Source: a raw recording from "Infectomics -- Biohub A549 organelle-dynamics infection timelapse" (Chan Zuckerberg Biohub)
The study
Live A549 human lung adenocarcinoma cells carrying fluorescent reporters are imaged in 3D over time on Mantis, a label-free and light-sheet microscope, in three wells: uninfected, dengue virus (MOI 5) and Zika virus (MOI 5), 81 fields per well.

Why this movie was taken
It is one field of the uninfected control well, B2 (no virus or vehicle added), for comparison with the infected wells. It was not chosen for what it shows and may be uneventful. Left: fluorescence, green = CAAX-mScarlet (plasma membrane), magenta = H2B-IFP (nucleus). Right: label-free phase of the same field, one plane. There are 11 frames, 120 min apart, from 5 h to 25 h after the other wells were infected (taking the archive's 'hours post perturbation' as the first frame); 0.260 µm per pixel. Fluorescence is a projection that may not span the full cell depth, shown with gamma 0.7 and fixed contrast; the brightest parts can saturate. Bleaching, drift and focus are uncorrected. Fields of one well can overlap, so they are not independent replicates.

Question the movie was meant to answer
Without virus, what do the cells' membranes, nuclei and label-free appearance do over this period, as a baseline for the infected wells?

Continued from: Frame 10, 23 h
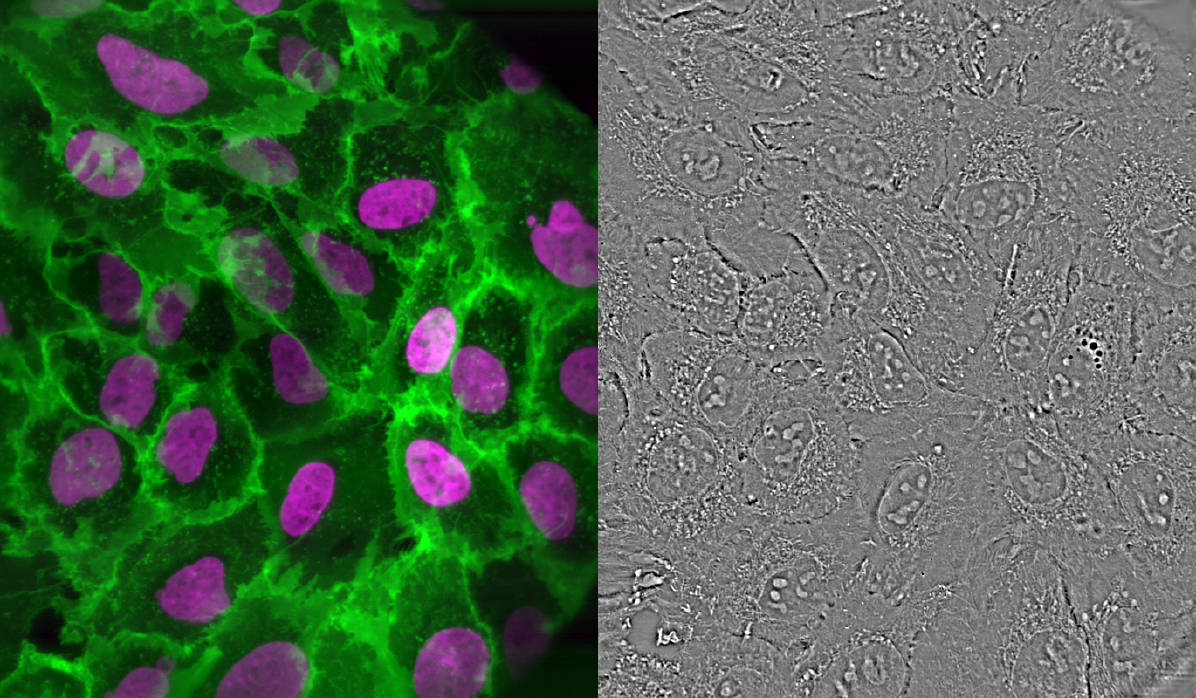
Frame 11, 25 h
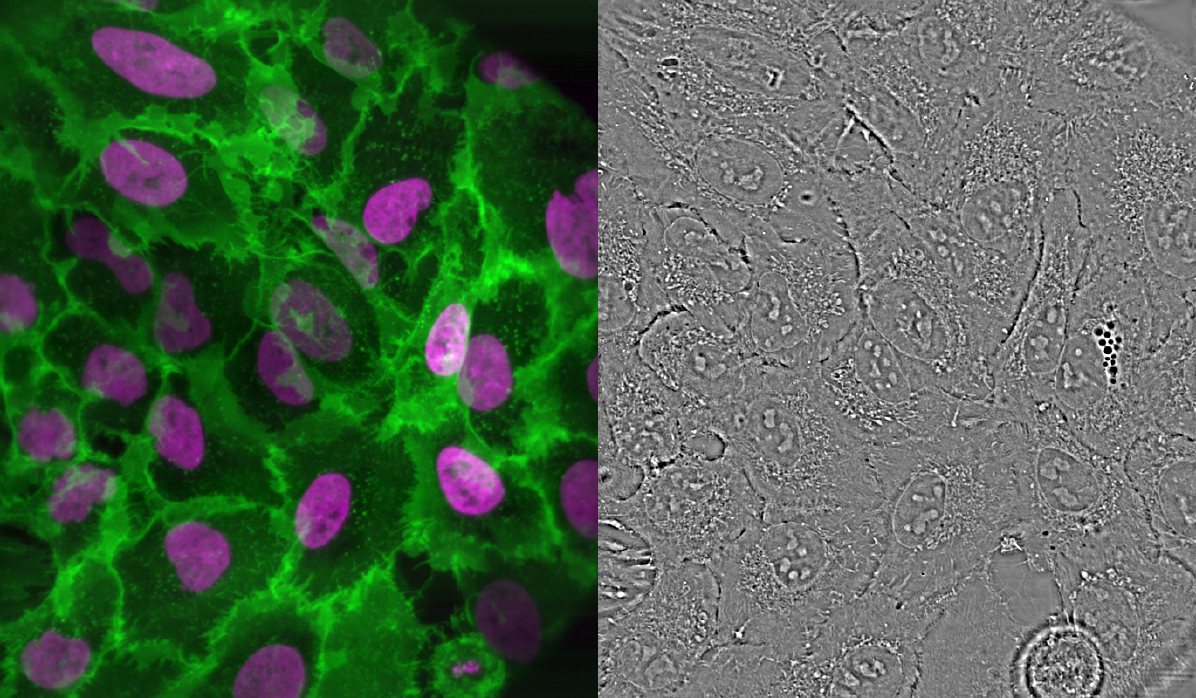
A seventh cell, at the lower right, has rounded up, most likely for mitosis. Its large interphase nucleus has become a small, irregular H2B mass inside a near-spherical, strongly haloed body with short fibres. Condensed chromosomes and cortical actomyosin tension would explain this, and its retraction probably opened the adjacent gaps. The chromatin may be in prometaphase or metaphase. Early apoptosis remains possible, since the recording ends here.

At the left, one large nucleus has very probably become two smaller, ragged ones about 17 µm apart, each with about half its total H2B and a granular cell body, as expected after division. The sixth cell's likely daughters have flattened and separated to about 24 µm, and one nucleus is now pinched at the waist.

Vacuoles in the right-hand cell have roughly doubled to about twelve, forming a chain, so they are persistent and probably still forming. The dim central cell has crawled about 19 µm and now presses against its neighbour.

Over 20 h, this uninfected baseline includes repeated division, constant migration, changing nuclear shapes and occasional vacuolation, without clear death.

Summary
These uninfected A549 cells behave as a growing epithelial layer: they crawl, spread into free space, exchange neighbours and divide. At 5 h they surround a central gap with taut, curved edges. The gap halves by 7 h and spreading cells have nearly closed it by 13 h; the upper free space follows by about 15 h, and by 21 h borders are almost continuous. Actin-driven lamellae, with daughters flattening after division, probably did this.

Division repeatedly reopens and refills the layer. A cell withdraws and its chromatin condenses, then two small, thick-edged daughters respread as their nuclei enlarge and nucleoli return. Likely newborn pairs appear at 7, 11, 15, 19, 21, 23 and 25 h. The 19 h pair followed rounding at 17 h, and the 21 h pair followed condensed chromosomes at 19 h. The persistently lobed nucleus most likely also divided between 17 and 19 h. At 25 h another cell is rounded with compact chromatin, most likely in mitosis. Nuclei in view rise from about 17 to 27, partly by cells moving in. Between divisions, nuclei indent, rotate and sometimes recover smooth outlines.

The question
Partly. The movie shows what healthy cells do without virus: membranes form increasingly continuous contacts (5, 13, 21 h), H2B shape and distribution change mainly with division and nuclear deformation (11, 15, 25 h), and phase shows nucleoli and perinuclear granules throughout. Temporary rounding, compact chromatin, indented nuclei and vacuoles (25 h) therefore cannot alone indicate infection, although Zika virus does induce vacuoles in other cell types (PMC9555206). No clear death was seen.

It cannot give reliable rates. One field sampled every two hours leaves mitoses and some cell identities unresolved. The displacement common to all nuclei is at most about 5 µm per interval, so drift does not explain moves of 20–35 µm. H2B brightness fell between 5 and 7 h here and in the four other control and infected fields compared, so that drop probably reflects bleaching or imaging rather than biology. Viral effects need the infected wells and more control fields.

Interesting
First, one cell went from a few scattered phase-dark bodies at 21 h to a cluster of about six at 23 h and a chain of about twelve, 1–2 µm wide, at 25 h. They are probably fluid-filled vacuoles, such as macropinosomes or swollen endosomes; I am confident of the structures, less so of their identity. Two other control fields showed no similar cluster at 21 or 25 h, so this looks uncommon. Fluorescent dextran uptake with LAMP1 and lipid-droplet labels would separate these from lipid droplets.

Second, mitotic rounding seems variable: the cell condensed at 19 h stayed elongated on short fibres, while the 17 and 25 h cells became rounded. In other cells, rounding requires focal-adhesion disassembly at mitotic entry (PMC9106588), so persistent adhesion, crowding or mitotic stage could explain this. Confidence is moderate, since each was caught once. Imaging every 2–5 minutes with actin and paxillin reporters, at different densities, would test it.

Third, the lower-left nucleus stayed lobed, usually with a small bud, from 5 h until it most likely divided, and a small round chromatin body lay beside its lower daughter from 19 to 23 h. A persistent lamina defect or earlier missegregation could cause this; the body may be the old bud or a new micronucleus, as HeLa cells with micronuclei often produce daughters with more (PMC2851613). The persistence is fairly clear, the cause is not. Lamin A/B1 staining, centromere FISH and lineage tracking would show whether daughters inherit abnormal shape or chromosome number.

